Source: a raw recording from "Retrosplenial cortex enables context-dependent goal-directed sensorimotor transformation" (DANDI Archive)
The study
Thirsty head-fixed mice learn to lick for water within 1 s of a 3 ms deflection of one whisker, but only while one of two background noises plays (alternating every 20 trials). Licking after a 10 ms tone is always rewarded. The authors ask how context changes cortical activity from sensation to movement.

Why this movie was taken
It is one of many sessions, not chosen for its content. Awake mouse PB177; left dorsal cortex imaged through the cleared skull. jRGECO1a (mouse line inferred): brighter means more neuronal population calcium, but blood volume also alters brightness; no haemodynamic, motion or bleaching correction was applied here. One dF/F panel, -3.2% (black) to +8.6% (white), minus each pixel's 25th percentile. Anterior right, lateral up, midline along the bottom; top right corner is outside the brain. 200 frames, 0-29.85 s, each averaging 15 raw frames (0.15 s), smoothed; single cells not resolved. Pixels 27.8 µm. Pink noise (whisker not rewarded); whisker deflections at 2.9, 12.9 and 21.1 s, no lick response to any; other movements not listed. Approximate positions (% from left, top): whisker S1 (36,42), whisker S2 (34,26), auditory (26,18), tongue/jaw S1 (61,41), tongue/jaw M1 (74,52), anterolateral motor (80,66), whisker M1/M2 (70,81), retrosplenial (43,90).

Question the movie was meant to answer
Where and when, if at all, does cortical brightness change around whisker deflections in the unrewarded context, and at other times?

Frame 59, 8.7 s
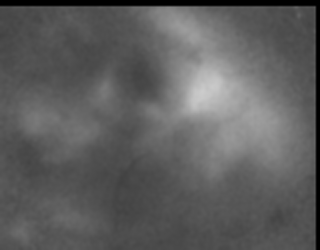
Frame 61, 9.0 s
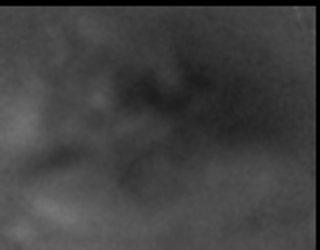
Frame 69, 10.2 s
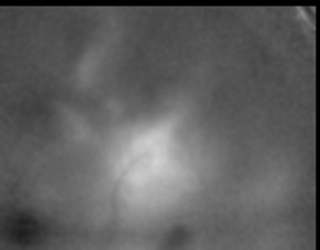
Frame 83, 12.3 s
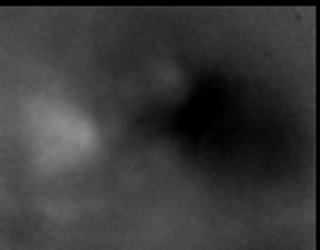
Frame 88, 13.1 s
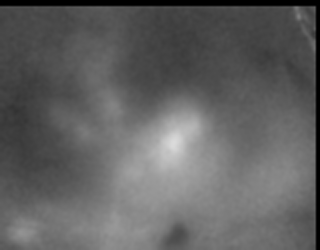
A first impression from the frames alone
A recurring frontal focus partners face/whisker S1; whisker motor cortex may lie anterolateral to the listed position. Seen: a rounded frontal focus recurs in nearly the same place at 8.4, 9.3, 24.6, 28.1 and 28.9 s (weaker at 18.8 s). Each time a focus is present in whisker/face S1. At 28.1-28.9 s probable visual cortex joins as a third node. The notes describe some of these foci but not the fixed pairing. Established: whisker S1 projects to a matching frontal whisker motor zone. Inference: this focus may be the functional whisker motor partner in this mouse. The conclusion that no whisker motor focus followed touch would then rest partly on a misplaced site. It could also be forelimb or neck motor cortex.

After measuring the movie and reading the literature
Frontal spot pairs with probable snout touch cortex
A small frontal spot in the mouse cortex repeatedly brightens together with a part of the touch map in front of the stimulated whisker's area (probably snout), in five of five calcium recordings, which fits a known point-to-point pairing of touch and movement maps rather than a misplaced whisker site.

What could not be tested comes first: there was no body mapping, face video, whole session or blood correction, so the body part and the cause of these events are inferred from position.

The observation holds. A rounded frontal spot at about 71-79% from left and 61-67% from top appears with a spot in anterior, lateral S1. In this clip 16 of 18 frontal peaks coincide with S1 activity, against 45% by chance. Local correlation is positive in 5 of 5 calcium movies from four mice, although clear frontal peaks are fewer and less strictly paired elsewhere. The visual partner is not consistent.

The interpretation needs splitting. 'A sensory area and its frontal partner' is supported. 'The motor partner of the stimulated whisker, so the listed site is misplaced' is not. I fixed two pairs from this clip: touched-whisker S1 with (72,76), and the anterior S1 focus with (77,64). Matched pairs beat crossed pairs in 4 of 4 held-out movies (pooled p=0.0001), also after removing forepaw and tongue/jaw signals or event frames. A finer claim, that the partner slides steadily as the seed slides, looked good by eye but its slope did not beat a circular-shift null (group p=0.12) and reversed in two movies without event frames. I do not claim a continuous map.

The tdTomato movie is not a clean negative. The sites correlate there too (0.74 locally), but the signal is small, vessel-shaped and without discrete peaks, and its two-pair score is 0.26 against 0.78-2.03. Averaging of 15 raw frames hides any lead or lag but cannot make two separate spots. The excerpts are 30 s clips.

Touch agrees. Local contrast rose at the listed whisker motor site in 11 of 12 deflections and at the reported focus in 2 of 12; in four no-lick deflections, 4 of 4 and 0 of 4. Whisker S1 itself rose in only 7 of 12, so single touches are weak evidence. Raw brightness at the focus did rise, within a broad wave. The first reader was partly right that the touched-whisker seed peak lies slightly off the listed point, about 0.4 mm in this clip.

Forelimb is unlikely. Mouth movement remains possible, because the focus is close to anterolateral motor cortex.

The source paper describes seed maps for fixed areas, and I found no anterior S1 seed. PMC11469677 already shows a reflected sensory-to-motor map with the same indicator. What is left is a second, more anterior pair in spontaneous activity: a modest extension.

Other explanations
1. Misplaced whisker motor site that hid a touch response (about 8%). For: in the main clip the C2-seed peak is at (72,76) or (72,72), not exactly (70,81). Against: local touch contrast is positive at the listed site in 11 of 12 and at the focus in 2 of 12; the focus follows another S1 site.

2. Forelimb motor cortex (about 5%). Against: S1 at (50,68) fits the paper's forepaw offset (1.5 mm anterior, 1.5 mm medial of C2); its seed partner is at (85,77), and with global signal removed it correlates -0.23 with the focus.

3. Tongue/jaw or anterolateral motor activity from mouth movements (about 20% as the body-part label). For: the focus is about 0.4 mm from the listed anterolateral motor site, correlating 0.95 after global regression. Against: tongue/jaw S1 local contrast is uncorrelated (-0.01), the pairing survives removing it, and no lick response followed any deflection in this clip. Spontaneous mouth movement is not excluded.

4. Blood, vessel or motion signal (about 7%). For: in the tdTomato movie the focus and S1 correlate at 0.74 locally, and high-pass seed maps reach 0.85. Against: that signal is small (local SD 0.07% against 0.14-0.37%), has 0 peaks >0.5%, is vessel-shaped and broad, and scores 0.26 in the two-pair test against 0.78-2.03.

5. Filter, wave spread or averaging artefact (about 5%). Against: unfiltered frames show the separate spots; global regression and three filter widths agree. Reverse frontal seeds are less orderly, with S2 and lateral sites competing, and anterior seeds blur into orofacial cortex in some movies.

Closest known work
PMC11469677 (opened; similar awake transparent-skull preparation, same indicator): optogenetic stimulation with jRGECO1a wide-field imaging and axon tracing show a mirror-reflected map, more lateral somatosensory sites going to more anterior motor sites, about half the size. Its discussion cites frontal whisker somatotopy (E2 more posterior than C2; Ferezou 2007; also Mao 2011, Matyas 2010; those not opened). Same: S1 position is copied in frontal cortex. Left as new: a pair from a more anterior S1 site, presumed snout, with a more lateral frontal partner, in spontaneous activity.

PMC13313688 (opened): seed maps of the same data for fixed areas; no anterior S1 seed found in the passages read.

PMC8285666 (opened): stereotaxic frontal sites (wM1 AP 1.0 Lat 1.0; wM2 AP 2.0 Lat 1.0; tjM1 AP 2.0 Lat 2.0; ALM AP 2.5 Lat 1.5) and a wS1-to-frontal sequence. Differs: task-evoked, no snout partner.

PMC5798595 (opened): optogenetic whisker-protraction hot spot at 1.6 mm lateral, 2.1 mm anterior in the average map, variable across mice; so a whisking role near the focus stays possible.

PMC3914153 (not opened; abstract): rat barrel-cortex projection map.

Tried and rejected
Continuous slide as a statistical result: not supported by the slope test (p=0.24-0.47 per calcium movie, group 0.12), so replaced by the fixed two-pair test. Control as a clean negative: withdrawn. Listed whisker S1 as the focus's partner: local r=0.14. Visual node as stable third partner: r=-0.01. Touch response at the focus: none locally; raw pooled touch does rise there (+1.16%, p=0.002), but so do all other sites tested except the S1 focus, with a broad rise. Single touches are not decisive: whisker S1 local contrast rose in 7 of 12. Lead or lag: not resolvable at 0.15 s. Whole-session mapping: not possible with these clips.

